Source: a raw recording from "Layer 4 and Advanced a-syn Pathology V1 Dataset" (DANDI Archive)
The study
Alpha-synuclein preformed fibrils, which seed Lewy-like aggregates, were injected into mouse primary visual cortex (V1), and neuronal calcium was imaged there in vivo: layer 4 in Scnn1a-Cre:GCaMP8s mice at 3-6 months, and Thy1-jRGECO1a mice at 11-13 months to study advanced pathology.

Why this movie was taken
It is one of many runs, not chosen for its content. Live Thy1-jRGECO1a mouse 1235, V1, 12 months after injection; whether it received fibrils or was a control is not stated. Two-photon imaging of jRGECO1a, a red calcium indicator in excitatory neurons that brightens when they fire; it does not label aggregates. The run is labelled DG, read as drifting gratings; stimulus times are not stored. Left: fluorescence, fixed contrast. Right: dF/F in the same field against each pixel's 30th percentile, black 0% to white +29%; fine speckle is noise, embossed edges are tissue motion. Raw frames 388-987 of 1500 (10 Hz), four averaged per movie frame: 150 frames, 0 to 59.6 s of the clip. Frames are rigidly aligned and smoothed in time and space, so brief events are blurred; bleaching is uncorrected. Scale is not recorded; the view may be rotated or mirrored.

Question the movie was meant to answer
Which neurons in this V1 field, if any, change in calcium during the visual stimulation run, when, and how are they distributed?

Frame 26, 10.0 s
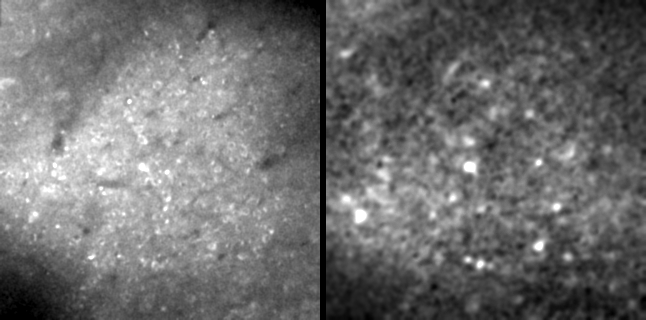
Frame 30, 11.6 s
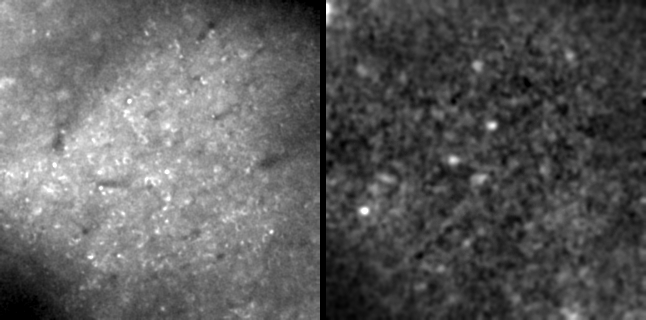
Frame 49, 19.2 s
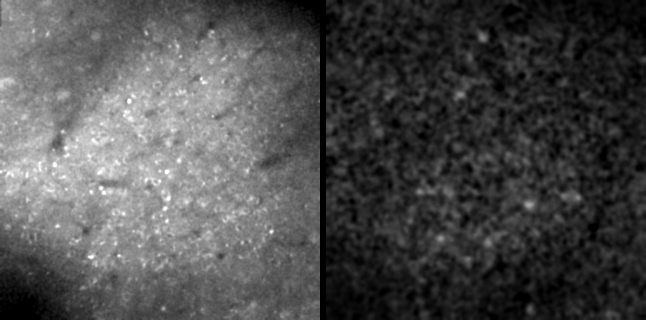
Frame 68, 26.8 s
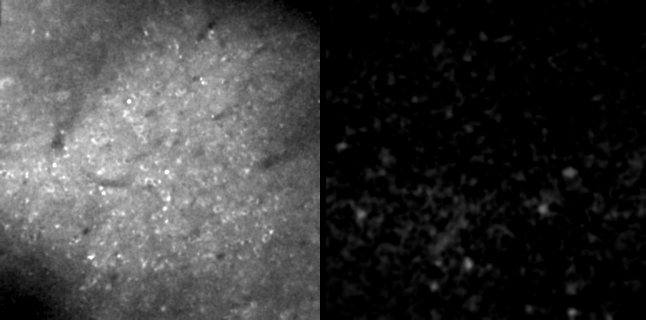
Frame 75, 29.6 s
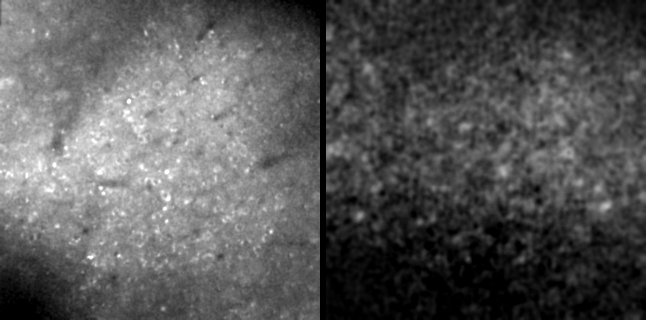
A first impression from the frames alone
Slow horizontal bands could be a rolling-bar alias of a rhythm near the 10 Hz frame rate, such as heartbeat. The notes dismissed line scanning because each band lasts a second or more. That does not follow for a periodic disturbance. A fluctuation close to an integer multiple of the frame rate hits almost the same rows in every frame, so it appears as a band that persists and drifts for seconds. Mouse heart rate can lie near 10 Hz, and pulsation moves cortex axially. The bands at 8.4, 13.6, 32.0, 35.6 and 44.0 s run along the rows and are usually single, as one cycle per frame would give. Such an alias could explain the shifting band position while leaving compact-cell events real. Against it, the steady puncta reportedly change little, and the 4 s cell recurrence is reported as absent in a spontaneous run.

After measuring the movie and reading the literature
Brightness bands partly follow a four-second clock
Broad brightness bands in this mouse visual cortex recording were suspected to be a scanning artefact of the heartbeat, but about a third of the signal repeats on a four-second clock in 14 of 15 cycles and the rest lacks the signature of a simple full-frame alias, so slow tissue signal explains the bands better, although the raw line-by-line test could not be run.

The decisive test, a line-by-line spectrum of the unaveraged raw movie, cannot be run here, and neither can an ECG or frame-rate comparison. What follows is indirect.

The bands exist. They vary along the picture's rows more than twice as much as along its columns, and row profiles hold 63% of the spatial variance. The first reader is right that a periodic disturbance near the frame rate can hold a band in place for seconds. When scanning fills the frame time, though, the bottom row is followed at once by the next top row, so top and bottom must vary together. A simulated alias added to the spontaneous run gave a top-bottom correlation of +0.44 to +0.70. The real movie gives -0.63, and one fixed mode dominates. A 2% alias added to the movie itself would have moved that to -0.33; 1% would be hard to see.

Part of the band signal keeps time. Its pattern repeats every 4 s in 14 of 15 cycles, against 3 of 15 in the one spontaneous run, and one frequency bin holds 21% of its power. A heart would have to stay at a fixed offset from 10 Hz for a minute. A steady vibration could, but would give equal amplitude in every row and a phase sweep of about 3.5 s. Instead the upper two thirds rise together, and the bottom is weak and about 0.85 s earlier.

The change is diffuse, and the locally brightest pixels change less in 10 of 10 strips of two movies. V1 neuropil is known to respond to gratings over long distances (PMC5519560). Grating-paced neuropil is therefore the likeliest source of the clocked part, about 70%. Stimulus times are not stored, so the link to gratings is an inference.

Several results go against this reading or limit it. The clock explains only 31% of band variance. The band repeat is seen in 2 of 5 grating-labelled runs and fails in three. In the main movie the bottom-top template match and a small row-differential shift also carry the 4-s line, so motion may contribute. The unclocked remainder has a flatter, more row-parallel edge, as an alias would. If scanning used only part of the frame time, the wrap test loses its power, and the substitute orbit test is weak. A small cardiac part in the remainder therefore stays possible. Blood shading is not excluded.

Row-aligned bands appear clearly in one of five other movies and are oblique in two runs of the same mouse. The heartbeat alias as main cause is not supported; the finding is ordinary, useful mainly as a caution.

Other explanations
1. Full-frame alias near 10 Hz (the first reader's idea) as main cause: about 3%. It makes top and bottom rows alike; observed residual correlation is -0.63, whereas an alias added to the spontaneous run gives +0.44 to +0.70. With the 4-s part removed it is still -0.67; an alias of 0.02 dF/F added to this movie gives -0.33, one of 0.01 gives -0.53, so a contribution of about 1% or less is not excluded. A stable 9.75 or 10.25 Hz source would give equal amplitude in all rows and a phase sweep of about 3.5 s; not seen.
2. Alias with shorter scanning time: about 7% as a contributor to the unclocked part. The wrap test weakens at 80% of frame time (control -0.08) and is blind at one third (-0.8). The flatter edge of the unclocked part speaks for it. Against it: orbit of global versus gradient is less ring-like (radius CV 0.58) than simulated controls (0.37-0.46), and the band-to-global correlation is -0.30 against about 0; controls overlap on rotation, so this is weak.
3. Slow axial or in-plane motion of a tilted field: about 15% as main cause, more as contributor. For: template match falls in bright bands (r=-0.37) and bottom-top match and row-differential y carry the 4-s line. Against: row-differential shift is only 0.04-0.06 px SD, correlation with bands 0.15 and 0.02, and mean dx and dy are not on the clock.
4. Blood shading: about 7%. Published size about 1%, gratings lower GFP signal (PMC12119086).
5. Laser or detector gain: about 2%; fine gain well below 1, bright pixels change less.

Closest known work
Nearest: PMC5519560 (opened at passages). Mouse V1 neuropil responds reliably to drifting gratings, is coherent over at least 200 um and declines slowly with distance. Same: diffuse grating-related neuropil signal. Left as new: only that in 2 of 5 grating-labelled runs here the repeating signal has a step-like band layout, cause unknown.
PMC6181368 (opened at passages): Thy1-jRGECO1a mice, V1 grating responses, lysosomal accumulation giving background fluorescence, which fits weakly changing bright puncta. No bands in the passages read.
PMC12119086 (opened at passages): GFP changes of about 1% with locomotion and gratings, spatially heterogeneous; a rival.
PMC6230988 (opened at passages): respiratory aliasing in rodent fMRI, tested by changing sampling rate; same logic as the first reader's idea, other modality.
PMC8643497 (abstract opening only): cortical dysfunction after alpha-synuclein seeding; bands not mentioned there.

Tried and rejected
Decisive raw line spectrum, ECG and another frame rate: not possible here. Two-dimensional spectral asymmetry: about 0 in the main movie but weak in jittered controls too, so not used as proof. Ring-orbit test for partial-frame alias: favours no alias, but controls overlap. Dark-region test: ratios in 690 scatter with large-scale brightness (0.15 to 0.42 in the bottom strip, highest in the dimmest fifth in three strips), not decisive. Broad 4-s scan replaced by exact-bin and leave-one-cycle-out tests. A check failed on a syntax error, rerun as a check. Searches for heartbeat aliasing in two-photon imaging returned no direct precedent.
Processing: averaging four frames passes only about 9.5-10.5 Hz at over 60% amplitude. By calculation, it also folds 2.25 or 2.75 Hz (breathing range) to 0.25 Hz at roughly a tenth of its size; a one-bin line would need very steady breathing, untested. Rigid alignment and the percentile baseline cannot create a 4-s clock present in only some movies (inference). The 60-s excerpt limits the cycle count to 15.

